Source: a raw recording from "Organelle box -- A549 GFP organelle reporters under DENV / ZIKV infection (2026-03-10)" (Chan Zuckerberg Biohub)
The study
Live A549 human lung adenocarcinoma cells, each well carrying one GFP-tagged organelle marker, were imaged in 3D every 6 h on a spinning-disk confocal, in two uninfected wells, one Dengue-virus well and one Zika-virus well. The collection pairs organelle reporters with label-free phase across these conditions.

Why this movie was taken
It is one of 16 fields from the Dengue well (C3) with this marker; 15 Zika fields and 31 uninfected fields share its layout and contrast. Nobody chose it for what it shows. Left: GFP-tagged ACTB, a marker for the actin cytoskeleton, as a maximum projection that may not span the cells' whole depth (gamma 0.7; the brightest parts can saturate). Right: label-free phase reconstructed from brightfield, one plane. No channel reports which cells are infected. There are four frames, at 0, 6, 12 and 18 h after the first; filming began a few hours after virus was added, dose not given. 0.353 µm per pixel. Cells can move, divide or detach unseen between frames. Bleaching, drift and focus are uncorrected, and fields of one well may overlap.

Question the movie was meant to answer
Do the actin reporter, cell shape and cell number change over 18 h in a Dengue-exposed well, and does any change differ from uninfected wells?

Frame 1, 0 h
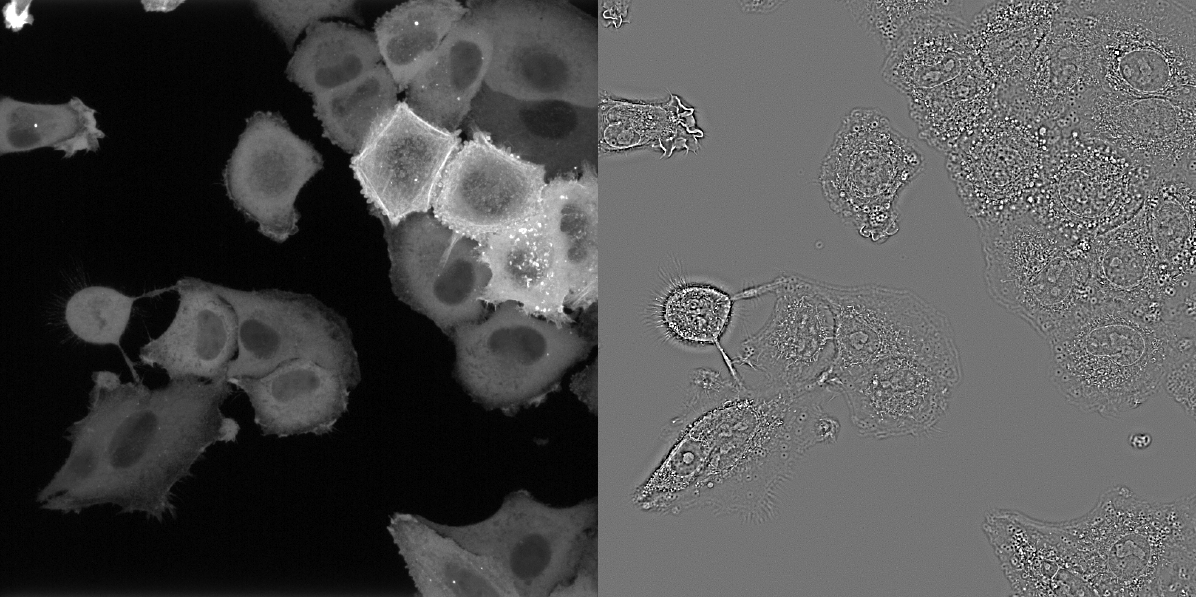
These A549 lung epithelial cells spread, grip their neighbours and crawl by cycling actin between soluble monomers and filaments, which build the cortex, protrusions and contractile bundles. GFP-ACTB reports both pools, so a haze through the cytoplasm is largely unassembled actin, whereas lines and rims are filaments. Dengue virus replicates on ER membranes, and in an endothelial-like line infection rearranged actin filaments [PMC2930870]. The experiment asks whether actin, shape or cell number shift over 18 h, but nothing here shows which cells are infected.

A few hours after virus addition, most cells are well spread, in a cohesive island and smaller groups. Most carry diffuse actin that is sparser in the nucleus, as expected because cells export actin from it. Two adjacent bright cells have assembled thick bundles along their borders, probably contractile, and small surface protrusions; a bright neighbour holds actin-rich puncta, which could be endocytic structures or reporter aggregates. Because expression varies between cells, brightness alone cannot mark infection. A lone cell pushes out a ruffled edge, probably migrating. Another has rounded up, bristling with fine fibres that still tether it to neighbours. Its smooth oval nucleus is gone, and a small irregular patch at its centre excludes actin, as condensed chromosomes would, so it is very probably in mitosis rather than detaching.

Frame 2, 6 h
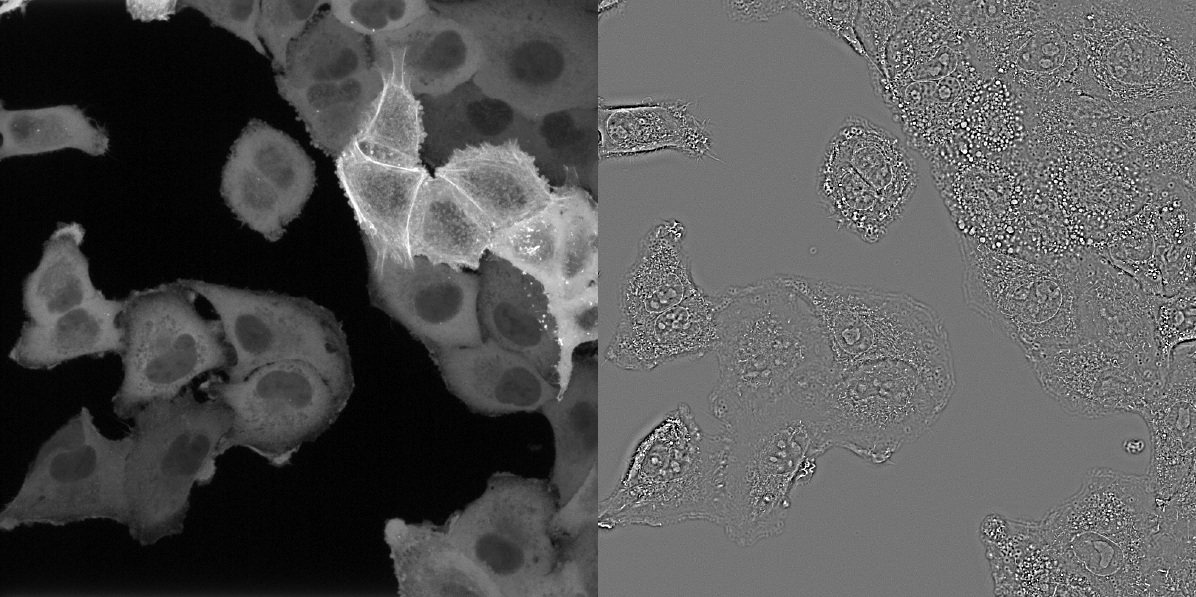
Cells are still proliferating in the virus-exposed well. The rounded, tethered cell has been replaced by two spread cells side by side, now joined to the neighbouring group, which supports the mitotic reading. In the same group a thin, dim cell has become two spread cells with the same reporter level, beside a nearly reporter-free neighbour, and this too is probably a division. The isolated cell now contains two nuclei. A straight seam lies between them in phase, but it runs about 15 µm of the cell's 33 µm breadth along that line and no actin-rich border follows it, so the nuclei may belong to new daughters or to one cell that has not separated.

The two bundle-rich cells have become four with similar brightness and architecture. Both probably divided: daughters inherit similar reporter levels and rebuild contractile actin along their shared borders. Their bundles now run across several contacts, with fibres and spiky protrusions at outer edges. Spread of a virus-induced state to dim neighbours is a less likely explanation, but the divisions themselves were not captured.

The punctate cell keeps its bright clusters, and its bright group now extends a tapered process along the neighbours. The ruffling lone cell has lost its large ruffles, showing that protrusion is still being remodelled. No clear cell loss or general actin collapse is visible.

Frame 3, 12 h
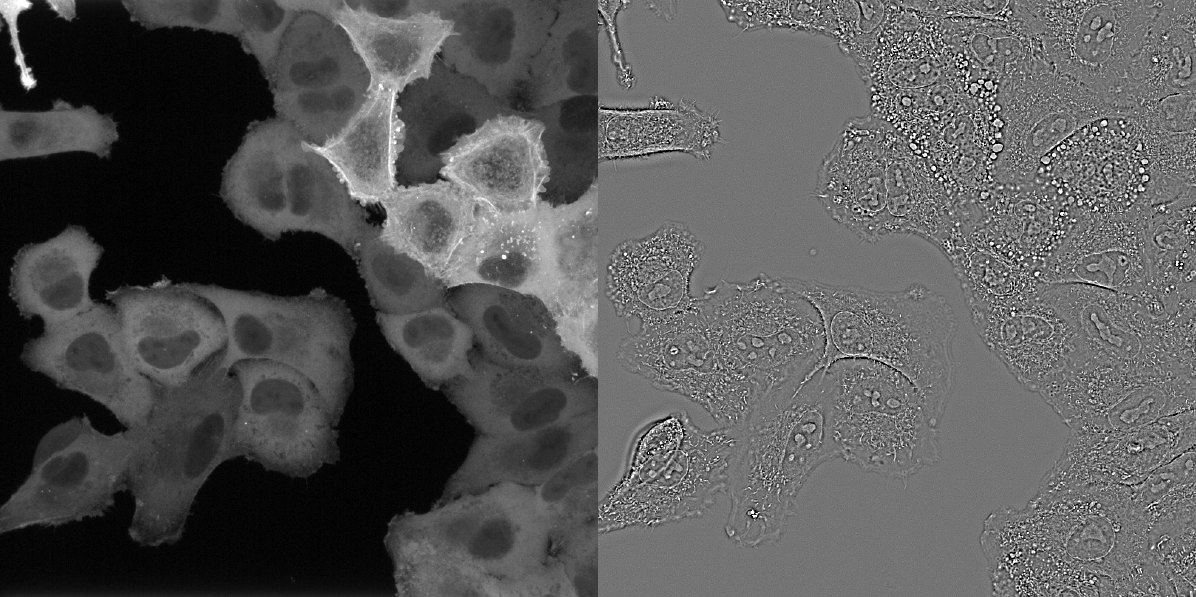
The epithelium is rearranging its contacts rather than losing its actin. The four bundle-rich cells persist but have loosened into a chain: the broad contacts that carried shared bundles have shrunk to a narrow neck or corners, and a dim neighbour has pushed in between two of them. Each cell keeps actin cables along its own margins. Rounded protrusions, up to about 3 µm across, bulge beyond one such cable and match bright round bodies in phase, so they are probably blebs pushed out by a contractile cortex. Blebbing can precede death, but these cells remain spread and attached.

The isolated two-nucleus cell has spread and joined the island. Its nuclei still lie flattened against each other, and no border continues from between them to the cell's edge, so incomplete cytokinesis is now as plausible as paired daughters. The presumed daughters of the rounded cell have separated further. Cells at the island's free margin have filled the bay that divided it from a neighbouring patch, and the bright group's tapered process has given way to a broader edge, showing active spreading. Cell-covered area has grown from about half the field at the start to about two thirds. Nothing in this field alone ties these changes to Dengue.

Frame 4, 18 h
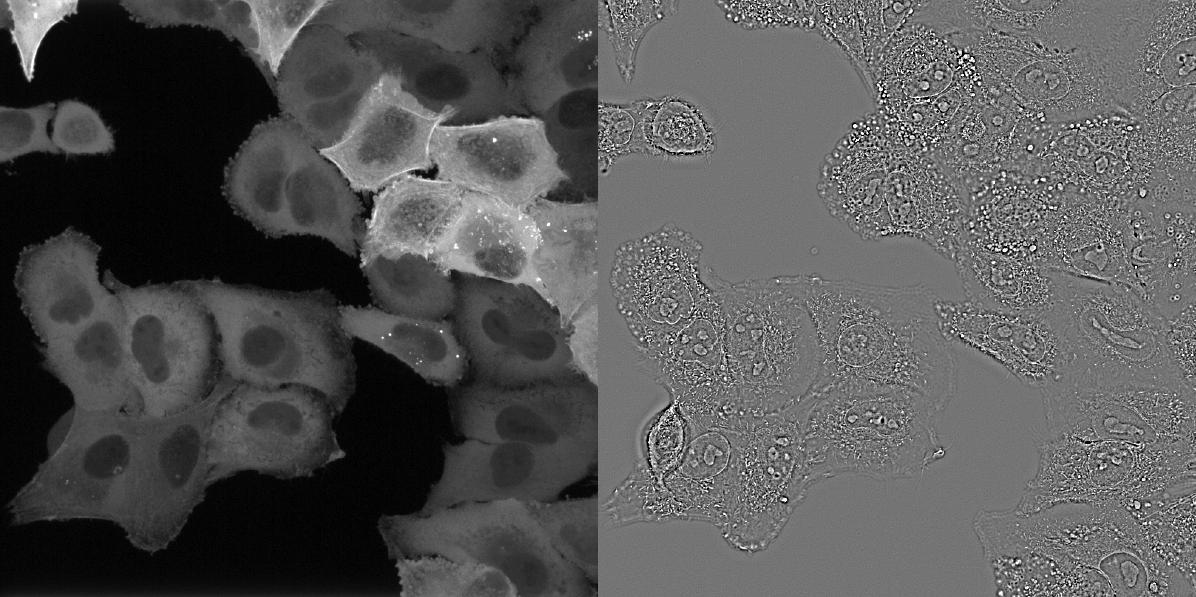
The epithelium keeps remodelling and sealing gaps, without clear loss of cells or collapse of actin. Three bundle-rich cells have re-formed a cluster with cables along their margins, while the fourth seems to have moved off along the island's edge, leaving a pointed tail. Their loosening was therefore partly reversible. Two cells of the cluster have smoother edges with fewer blebs, arguing against blebbing as a step toward death. Round bodies persist in phase, however, and small knobs stud the two-nucleus cell's margin.

That cell still holds paired nuclei with no border reaching its edge, which favours failed cytokinesis. In the separate group, cells have closed the gaps between them, bringing the thin, dim pair into broad contact again. The nearly reporter-free cell beside them has drawn in to a compact, phase-bright spindle; it could be preparing to divide, being squeezed by neighbours or starting to detach. The lone cell that ruffled at the start has become two compact cells separated by a narrow cleft, probably daughters. A dim island cell has polarised toward that group, extending a tapered process, and its actin-rich puncta are now much brighter. These may be endocytic actin or reporter aggregates; infection is unproven. Overall, spreading and motility continue over 18 h.

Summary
These A549 cells spread, adhere and crawl by cycling actin between monomers and filaments, and GFP-ACTB reports both pools. At 0 h most cells hold diffuse actin, two neighbours have built thick border bundles and surface protrusions, and a rounded cell is very probably in mitosis. By 6 h that cell has been replaced by two spread cells, a thin, dim cell by two and the two bundle-rich cells by four, all probably by division. The isolated cell now has two nuclei. At 12 h the bundle-rich cells have loosened into a chain and carry margin cables and probable blebs, and the two-nucleus cell has joined the island. At 18 h three bundle-rich cells are clustered again, while the fourth has probably moved away. The ruffling lone cell has become two, the separate group has closed its gaps, a nearly reporter-free cell has contracted, and an island cell has polarised with brighter actin-rich puncta. The system keeps proliferating, migrating and exchanging contacts, with no visible collapse of actin. Six-hour gaps leave the divisions and cell identities inferred.

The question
The movie answers this partly. Actin organisation and cell shape change, but locally and partly reversibly. Visible nuclei rise from about 22 to about 32 by 6 h and are about 29 at 18 h. Divisions, entry and exit all contribute, so this gives no growth rate. Cell-covered area rises from 49 to 67% of the field. The typical actin signal within cells falls about 16% by 18 h; it falls 14 to 18% in three uninfected fields and 11% in another Dengue field, so bleaching, spreading or thinning explains it as well as virus does. Covered area also rises in all of those fields, from 36–43% to 57–73% in the uninfected ones. Thus no Dengue-specific loss of actin or cells is evident here. The comparison is weak: few fields, which differ in starting density, unseen detachment, and infected cells unidentified. A subtle effect is not excluded.

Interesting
1. One cell holds paired nuclei from 6 to 18 h with no border reaching its edge, and an island cell shows a similar pair throughout. Failed cytokinesis is likeliest for the first, though fusion or close-pressed daughters are possible. Confidence is moderate. In an uninfected field two adjacent cells lose their cleft by 12 h, leaving several nuclei in one outline, so this need not be viral. Imaging every few minutes with membrane and DNA labels would decide, and multinucleate cells could be counted across all wells.

2. Strong bundles and high reporter level persist together in probable sister cells. This could be an inherited contractile state or a consequence of GFP-ACTB overexpression. Confidence in the association here is high, in its cause low: a bright cell in an uninfected field lacks such thick border bundles, so high expression alone may not suffice. Phalloidin and phospho-myosin staining across expression levels, with a viral antigen stain, would separate these from infection.

3. Round bodies in phase are abundant in the bundle-rich cells from 0 h and line the two-nucleus cell's margin at 18 h. Some match actin-reporter knobs and are probably blebs; others could be vacuoles or lipid droplets, which Dengue increased about threefold in hamster cells by 48 h [PMC2760139]. A cell packed with similar bodies also appears in an uninfected field, so they do not mark infection. Confidence in their identity is low. Membrane and neutral-lipid dyes, with myosin inhibition, would distinguish them.

